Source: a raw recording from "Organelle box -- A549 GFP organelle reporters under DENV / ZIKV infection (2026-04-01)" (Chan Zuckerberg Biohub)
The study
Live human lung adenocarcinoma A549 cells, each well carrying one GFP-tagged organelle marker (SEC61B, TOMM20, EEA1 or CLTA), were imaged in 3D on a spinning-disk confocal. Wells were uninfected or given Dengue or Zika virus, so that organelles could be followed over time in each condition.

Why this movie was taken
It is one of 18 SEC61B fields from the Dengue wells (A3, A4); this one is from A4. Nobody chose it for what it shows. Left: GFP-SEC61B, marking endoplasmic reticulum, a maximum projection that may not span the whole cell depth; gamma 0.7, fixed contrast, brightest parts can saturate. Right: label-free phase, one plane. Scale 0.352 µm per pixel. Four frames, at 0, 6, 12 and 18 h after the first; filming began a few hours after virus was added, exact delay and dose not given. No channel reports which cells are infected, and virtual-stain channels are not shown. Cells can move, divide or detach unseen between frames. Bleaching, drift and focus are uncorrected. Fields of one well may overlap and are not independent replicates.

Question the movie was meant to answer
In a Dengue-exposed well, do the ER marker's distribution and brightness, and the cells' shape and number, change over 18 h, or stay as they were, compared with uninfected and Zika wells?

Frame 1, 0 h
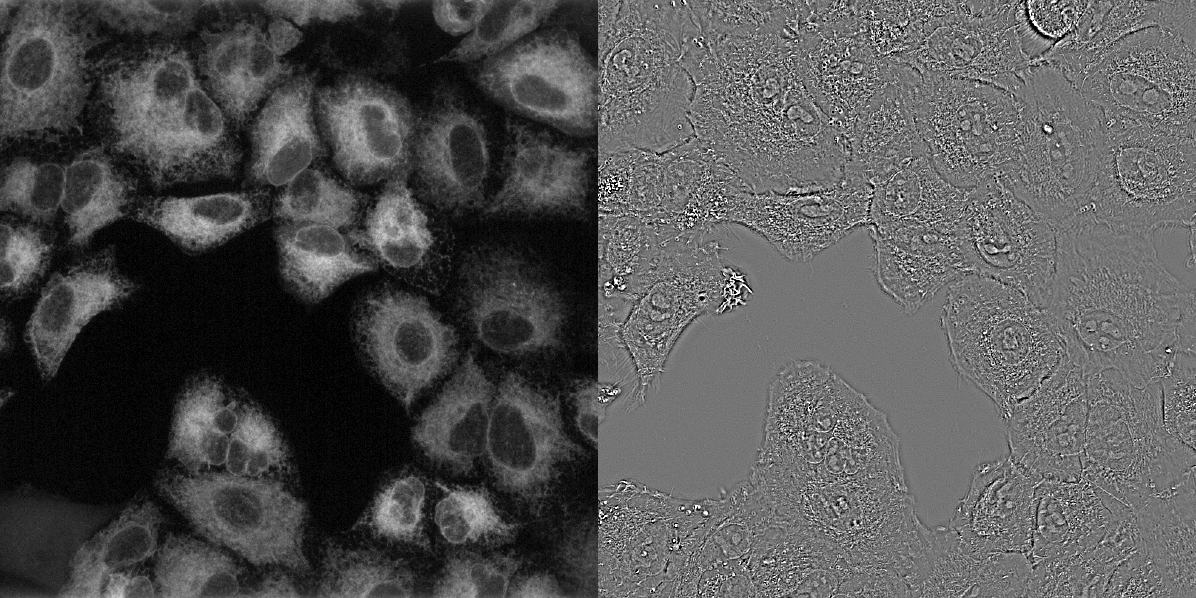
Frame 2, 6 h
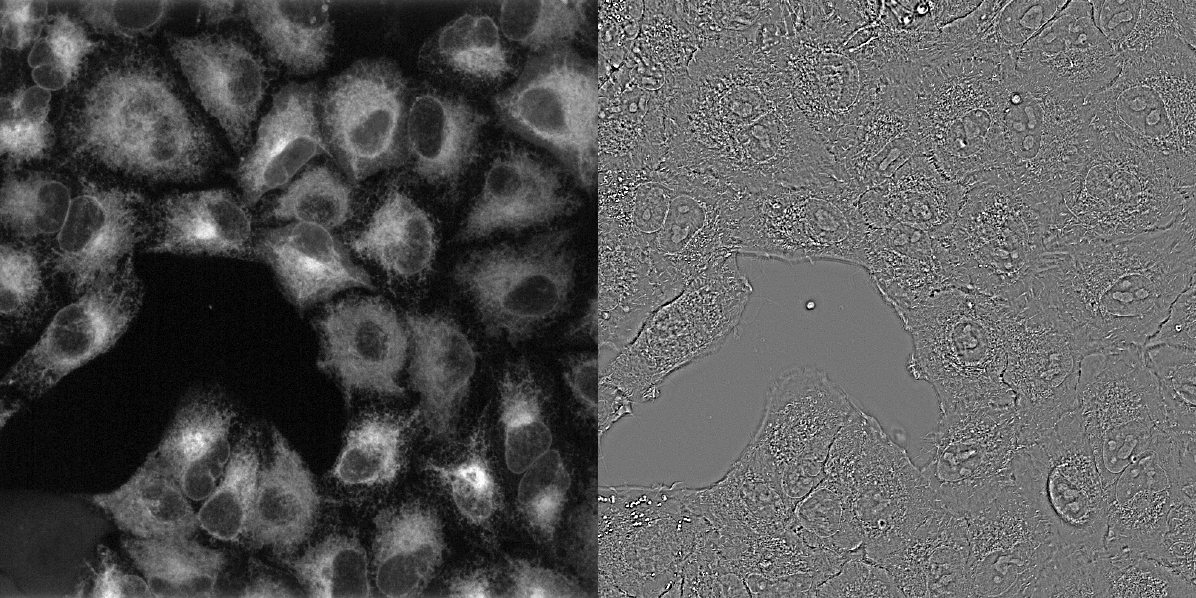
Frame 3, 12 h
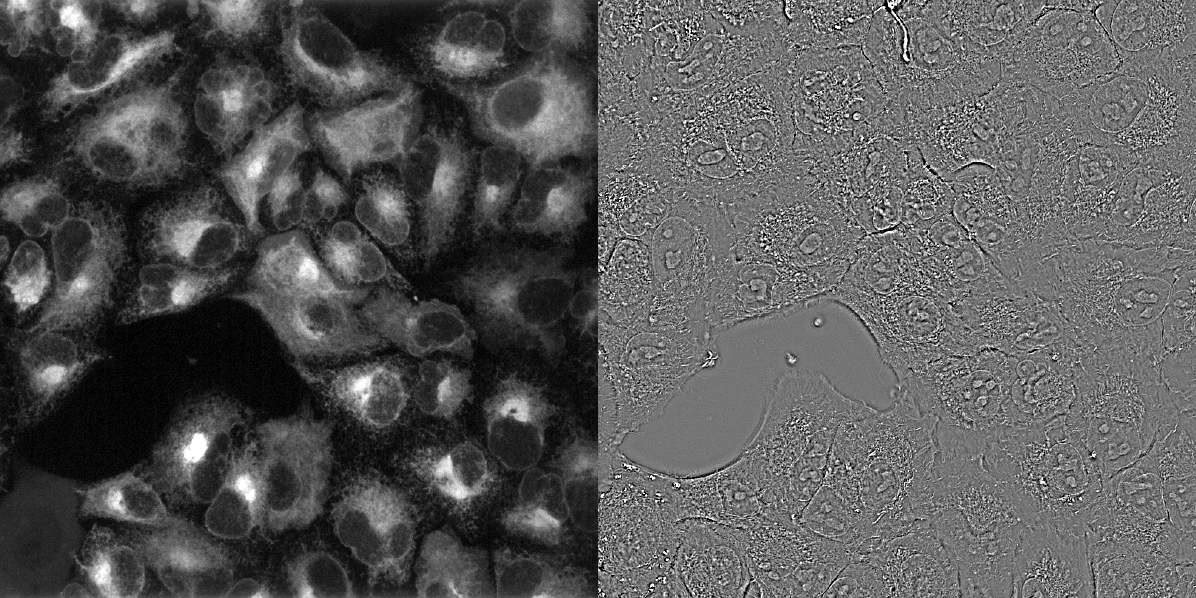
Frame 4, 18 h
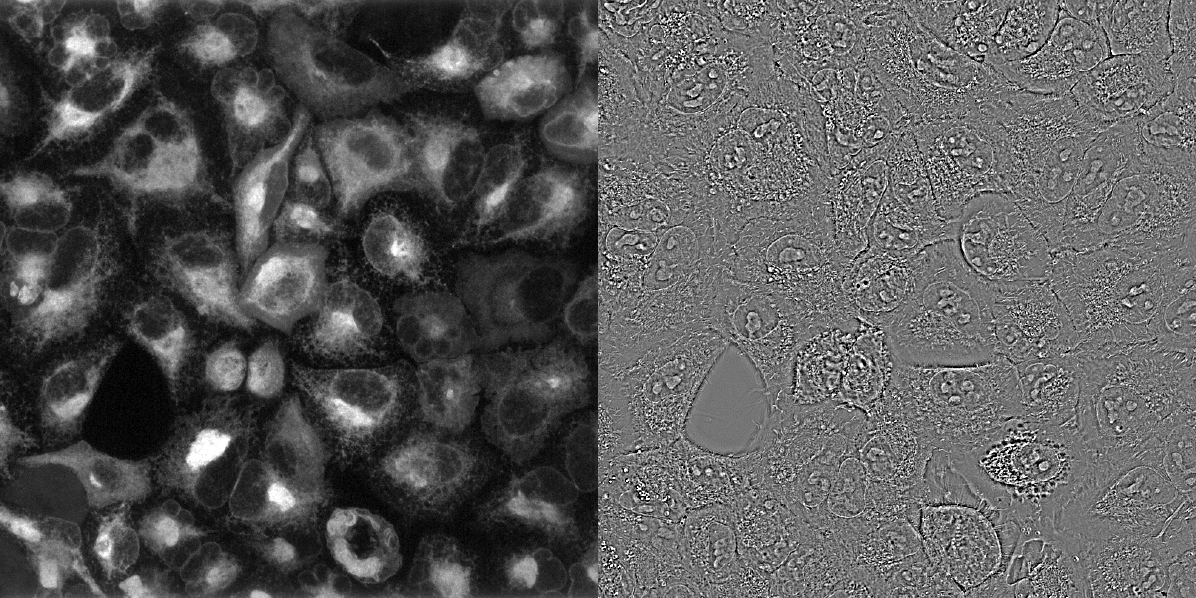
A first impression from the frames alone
SEC61B condenses into one juxtanuclear mass per cell while the outer ER thins. Seen: patches begin at 6 h, are common and compact at 12 h, and persist at 18 h. In the lower-margin cell the mass becomes saturated and nearly doubles between 12 and 18 h (about 70 to 125 µm², from the notes) while its outer network dims to sparse lace. Established: flaviviruses remodel ER close to the nucleus, and Dengue protease can cleave the ER-phagy receptor FAM134B. Inference: existing ER is drawn into one site, perhaps with reduced ER turnover. The compared uninfected fields lacked such masses, but infection is not reported in single cells.

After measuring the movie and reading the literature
ER clumps beside the nucleus in Dengue wells
In fields from both Dengue wells, the endoplasmic reticulum marker of about half to two thirds of scored sites gathered into a bright clump beside the nucleus by 18 hours, which two uninfected fields did not show; this resembles ER gathering already published for Zika and Dengue viruses.

What cannot be tested comes first. Nothing marks infected cells, there is no untagged ER protein or EM, and the signal is a partly saturated maximum projection. Cause, membrane type and conservation of ER are therefore inference.

What is seen: the ER marker starts as a broad perinuclear haze with a lacy periphery and by 12-18 h is often gathered into a compact bright mass against the nucleus. Peaks whose core exceeds 3.5x its surround go 0/31, 5/32, 25/38, 31/47. By eye, about 27 of about 43 scored cells carry a separate mass at 18 h, so 'one per cell' is too strong. At 18 h the two other Dengue fields, one in each well, give 28/44 and 32/51; the two uninfected fields give 0/29 and 0/34. A stricter surround lowers the Dengue counts to 29/47, 15/44 and 25/51 and leaves the uninfected at zero. A coverage-matched uninfected frame lacks the effect.

The outer thinning is weaker. The surround falls from 0 to 18 h in all three Dengue fields, but one uninfected field also falls slightly (0.174 to 0.166), and with dim gaps excluded the A3 Dengue field does not change (0.165 to 0.164). Core brightness also dips between 12 and 18 h in all three Dengue fields. In the single lower-margin cell the mass grew from 60 to 115 µm² and reached about 65% of projected signal, yet one radial sector hardly dimmed and the total rose. Existing ER being drawn in is plausible, but added membrane or marker is not excluded.

Could image handling have made this? Focus and crowding do not explain masses confined to Dengue wells: fine texture is stable and contrast is fixed. A maximum projection does not add up thickness, but it and saturation can distort areas, fractions and totals, so those figures are not a mass balance.

The best reading is virus-driven gathering of ER into a perinuclear compartment. The nearest paper I opened, PMC10754076, shows ER clusters converging by the nucleus into 50-300 µm² compartments holding about half the ER, with viral proteins and dsRNA, mainly for Zika, and states the same for Dengue. PMC9640912 and PMC7708840 report related changes. What remains is a new cell line, marker and time course. FAM134B cleavage is published but untested here.

The one Zika field opened (5/34 peaks, with spots and rimmed vacuoles in some cells) may differ from Dengue, but a single field with unknown infection rate cannot show it.

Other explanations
1. Added ER membrane or marker together with gathering: likely contributes, about 50% as a component. Total projected signal in the one tracked cell rose 22% from 6 to 18 h, and perinuclear ER signal rises in live Dengue-infected U2OS cells (PMC9640912). Against: it would not by itself give compact masses.

2. Blocked ER turnover through FAM134B cleavage: about 10% as main driver. Cleavage is reported (review PMC13392929). No turnover measurement exists here.

3. Stress or misfolded-protein compartment, or stacking of the tagged protein set off by infection: about 12%. The tag alone is disfavoured, 0/63 peaks pass at 18 h in uninfected reporter cells. No untagged ER protein to exclude it fully.

4. Crowding: <3% for the masses (coverage-matched control lacks them); it could explain part of the outer dimming.

5. Focus, projection, display or saturation: <3% for the masses. The projection could distort sizes, fractions and totals.

6. Another difference between wells (inoculum medium, reporter batch): about 5%. Fields look alike at 0 h, but only two wells per condition and no mock-inoculum detail.

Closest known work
Nearest: PMC10754076 (opened). Live imaging shows flavivirus clustering host ER and converging it into perinuclear compartments of 50-300 µm² with about 50% of cell ER, rising from 16 hpi. Mostly Zika in HeLa with an RR-mNeonGreen marker; Dengue stated in its Fig. S2B-E (not seen). Left as new here: only A549, GFP-SEC61B, and a Dengue time course at 6 h steps, without viral stain.

PMC9640912 (opened): live U2OS cells with Dengue show rising perinuclear ER intensity over 20 h, correlated with an infection reporter, not in mock. Differs: KDEL marker, widefield; intensity rather than mass size in the passages read.

PMC7708840 (opened): Zika in U87 with Sec61β-GFP, fixed STED; dense crescent-shaped central ER overlapping dsRNA. Same marker, other virus, no time course.

PMC13392929 (opened): review citing Lennemann and Coyne 2017 for FAM134B cleavage. Mechanism only.

PMC3366941 (search abstract only): early ER rearrangement and expansion after DENV-2.

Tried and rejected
An absolute brightness threshold was rejected because bright uninfected cells pass it (A1: 8 regions at 0 h). Field-wide median ER signal did not show consistent outer thinning (fell in A4 fields, 0.128 to 0.104 and 0.110 to 0.098; flat in A3, 0.116 to 0.117). A stricter surround cutoff removed the A3 thinning and halved one A4 field's count, 28 to 15 of 44. Phase in the lower-margin area showed no obvious dense body at the mass, in a single plane. Automated per-cell segmentation was not attempted; the cell count is by eye in one frame.

